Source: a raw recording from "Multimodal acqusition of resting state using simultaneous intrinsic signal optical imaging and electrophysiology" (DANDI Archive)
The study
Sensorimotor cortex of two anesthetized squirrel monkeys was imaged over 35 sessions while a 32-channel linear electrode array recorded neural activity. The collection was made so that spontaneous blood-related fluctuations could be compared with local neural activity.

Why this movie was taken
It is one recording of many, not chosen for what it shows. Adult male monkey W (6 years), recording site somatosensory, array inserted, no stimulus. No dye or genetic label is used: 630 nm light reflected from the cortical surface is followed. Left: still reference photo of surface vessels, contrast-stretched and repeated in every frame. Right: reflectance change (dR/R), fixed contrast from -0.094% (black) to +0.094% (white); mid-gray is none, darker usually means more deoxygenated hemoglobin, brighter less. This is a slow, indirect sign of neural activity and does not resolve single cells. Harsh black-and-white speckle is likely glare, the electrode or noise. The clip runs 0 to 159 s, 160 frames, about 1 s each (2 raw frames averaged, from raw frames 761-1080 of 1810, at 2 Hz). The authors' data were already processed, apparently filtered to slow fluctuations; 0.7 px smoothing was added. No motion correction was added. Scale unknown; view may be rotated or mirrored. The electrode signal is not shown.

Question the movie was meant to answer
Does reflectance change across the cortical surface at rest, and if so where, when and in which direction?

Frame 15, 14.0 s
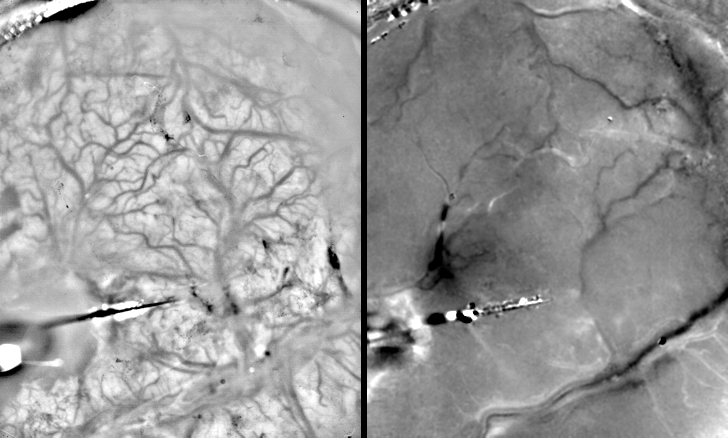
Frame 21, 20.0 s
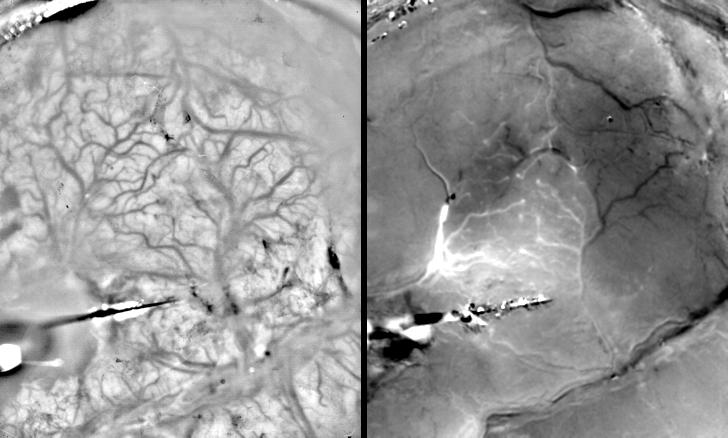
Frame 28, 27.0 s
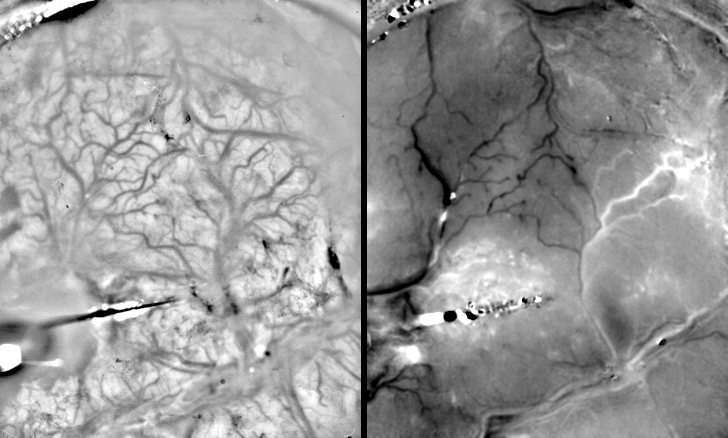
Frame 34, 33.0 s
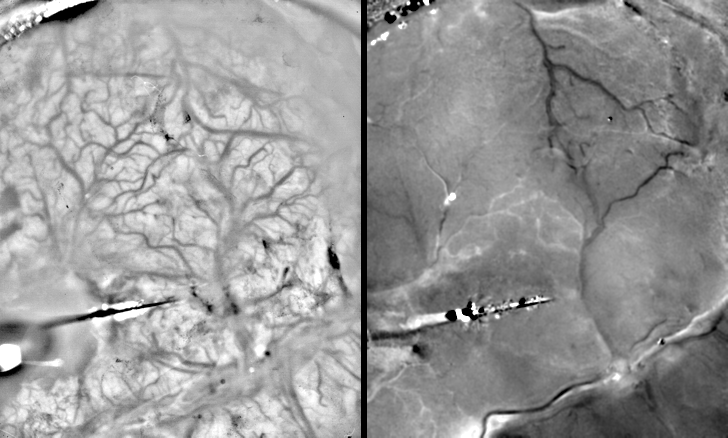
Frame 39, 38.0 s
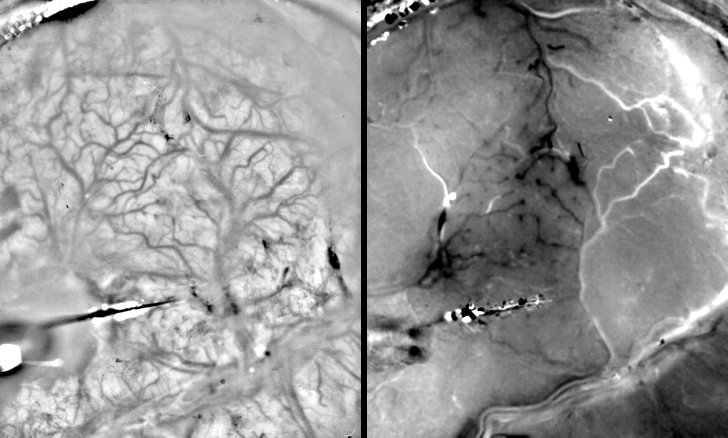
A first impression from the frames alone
A second candidate artery: the straight vessel repeatedly opposes the neighbour's lower draining branch. Seen: against its surroundings the straight vessel is dark when the lower branch is bright (27, 63-64, 145-149 s, faintly at 40-45 and 90 s) and bright when that branch is dark (13-14, 31-33, 77, 121-127, 158 s). It is already dark at 20-22 s, before the branch is bright at 27 s. At 138 s both are bright, so the rule is not strict. It appears to match a straight vessel in the reference photo. The notes used it only near 145 s. Known: a widening artery absorbs more 630 nm light, while extra inflow clears deoxygenated hemoglobin from veins. Inferred: this may be the feeding artery of the neighbour, making a second artery-vein pair besides the arched vessel and showing arterial tone setting each territory separately.

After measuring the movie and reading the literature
A probable artery often opposes a nearby vein
In one recording of a resting, anesthetized monkey's cortex, a straight surface vessel that is probably an artery usually looked dark when a nearby draining vein looked bright and the reverse, but this particular pairing came back in only one of three other recordings of the same vessels.

Not tested, and needed: diameter from raw motion-corrected frames, angiography or green-light imaging, electrode signal, and the other 1490 raw frames. So vessel type, widening and cause are untested.

Seen. In this movie a straight vessel changes against its surroundings in opposition to the lower draining branch at 14 of 15 vein peaks and troughs, 10 of them with a clear vessel signal. r is -0.67, surrogate p 0.0004, stable in thirds, along the vessel and after motion regression. Most listed times hold, including darkening at 20-22 s and the exception at 138 s; 121-122 s and 40-45 s do not, and at 104-109 s the vein is bright with the vessel neutral. It is local contrast: raw cores are weakly positively related (+0.18). Lines placed near the vein often correlate as strongly, though with smaller amplitude.

Repeats. Three other movies of this monkey show the same vessels. The pair opposes in one: rec_16217872, 10 of 13 extrema, r -0.45. It is at chance counts in the others: 7 of 14 (r -0.33) and 8 of 14 (r -0.10), where the pair is near the frame edge. My first version missed these two. Against the upper vein the correlation is negative in all four movies, significant in three or four depending on trace. The second monkey was not tested.

Likely meaning. Connected vessels, including the arched one, change together while veins tend to change oppositely. The simplest reading, by established knowledge, is arterial blood volume against venous washout. An inert vessel or simple displacement fits poorly. Tissue leads the vessel by about 2 s; the vein's 0.75 s delay is not distinguishable from zero. No width change was shown.

Not supported. A separate artery-vein pair with its own tone: the vessel correlates with the arched artery and opposes other veins as much or more in two movies.

Could processing do it? A frame-wide signal seems to have been removed, which cannot by itself create centre-minus-flank opposition. Slow filtering leaves few cycles, and this excerpt may show the pairing at its strongest. Unknown spatial processing is not excluded.

Known. The nearest paper opened is PMC12715225: resting arterial vasomotion in rats with deoxyhemoglobin aligned to draining veins. Human fMRI has low-frequency artery-vein anticorrelation. What remains is one more example, in squirrel monkey, with inconsistent pairing. No source paper was found.

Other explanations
1) Movement (0.06): the relation survives motion regression and the main cross-profile component (85%) is one-signed; a smaller one (8%) is antisymmetric-like. Motion proxies came from processed dR/R, so this is not a full correction.
2) Inert vessel seen against changing tissue (0.05): against it, core-on-flank slope is 1.11-1.22 and S correlates +0.38 to +0.55 with its flanks.
3) A vein with opposite oxygenation (0.1): not excluded without angiography.
4) Two narrow-band rhythms lining up in a short clip (0.12): both peak near 0.05 Hz, with about 15 extrema; surrogates argue against it here, the two weak movies argue for taking it seriously.
5) Second, independently controlled artery-vein territory (the reader's strong claim, 0.08): S varies with the arched artery (0.48). In rec_16217872 it opposes distant veins as much as the lower branch (upper -0.56, left -0.52, lower -0.51), and in rec_16217864 the upper vein more (-0.64 against -0.33). For it: in the main movie the left vein is unrelated (-0.05).
6) Tissue around the vessel supplies the broad part of its profile: probably a contribution.

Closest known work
Nearest: PMC12715225 (opened, passages read). Anesthetized rats at rest: vasomotion near 0.1 Hz driven by the arterial tree; total hemoglobin follows the artery and deoxyhemoglobin the draining veins. Same: resting artery and vein signals with different hemoglobin content. Differs: rat, faster rhythm, multiwavelength. Left as new: only an example in squirrel monkey at one wavelength, near 0.05 Hz.
PMC12272202 (opened, passages read): human resting fMRI; reports that large arteries and veins are anticorrelated at low frequency, citing earlier work, though artery-vein correlations of both signs occur. Same: opposition. Differs: BOLD, large vessels.
PMC11931294 (opened, passages read): awake mouse artery and vein signals, locomotion-related.
PMC12361817 (search abstract only, not opened): mouse resting vasomotion of arterial-wall origin.
PMC9048976 (search abstract only, not opened): single-vessel imaging of visual cortex.

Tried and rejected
Corrected from my first version: I had said only one other movie shows these vessels. Re-inspection showed the same straight vessel and lower branch in rec_16217864 and rec_16217865 (matched by eye; automatic registration was unreliable, best match 0.16), and measuring them weakened the claim. In rec_16217864 at 20 s straight vessel and both veins look bright together.
Width change: not resolved; central peak on a pedestal, with only a weak double edge on the descending branch. Artery leading vein: interval includes zero. Independent territories: not supported. In rec_16217872 halves are uneven (-0.66, -0.33), and a far-right extension does not follow the seed (r -0.01), near a bright vein end. Left continuation against top vein (-0.84) may be flank contamination and is not used. In the offset tests the result depends on line placement: rec_16217872 ranges from -0.50 at -2 px to +0.04 at +4 px. Repeated frames: none, smallest mean difference 4.6 grey levels.
Processing: frame means are nearly constant (sd 4.2 against a pixel sd of 31.9), as if a frame-wide signal was removed. That can create opposition in raw traces, but a frame-wide constant cancels in centre-minus-flank contrast. Slow filtering (96-99% of power below 0.1 Hz) reduces independent cycles and can raise chance correlation; surrogates allow for this. Averaging two frames blurs lags below 1 s. The clip is 320 of 1810 raw frames, so the strength may belong to this excerpt. Spatial processing by the authors is unknown.

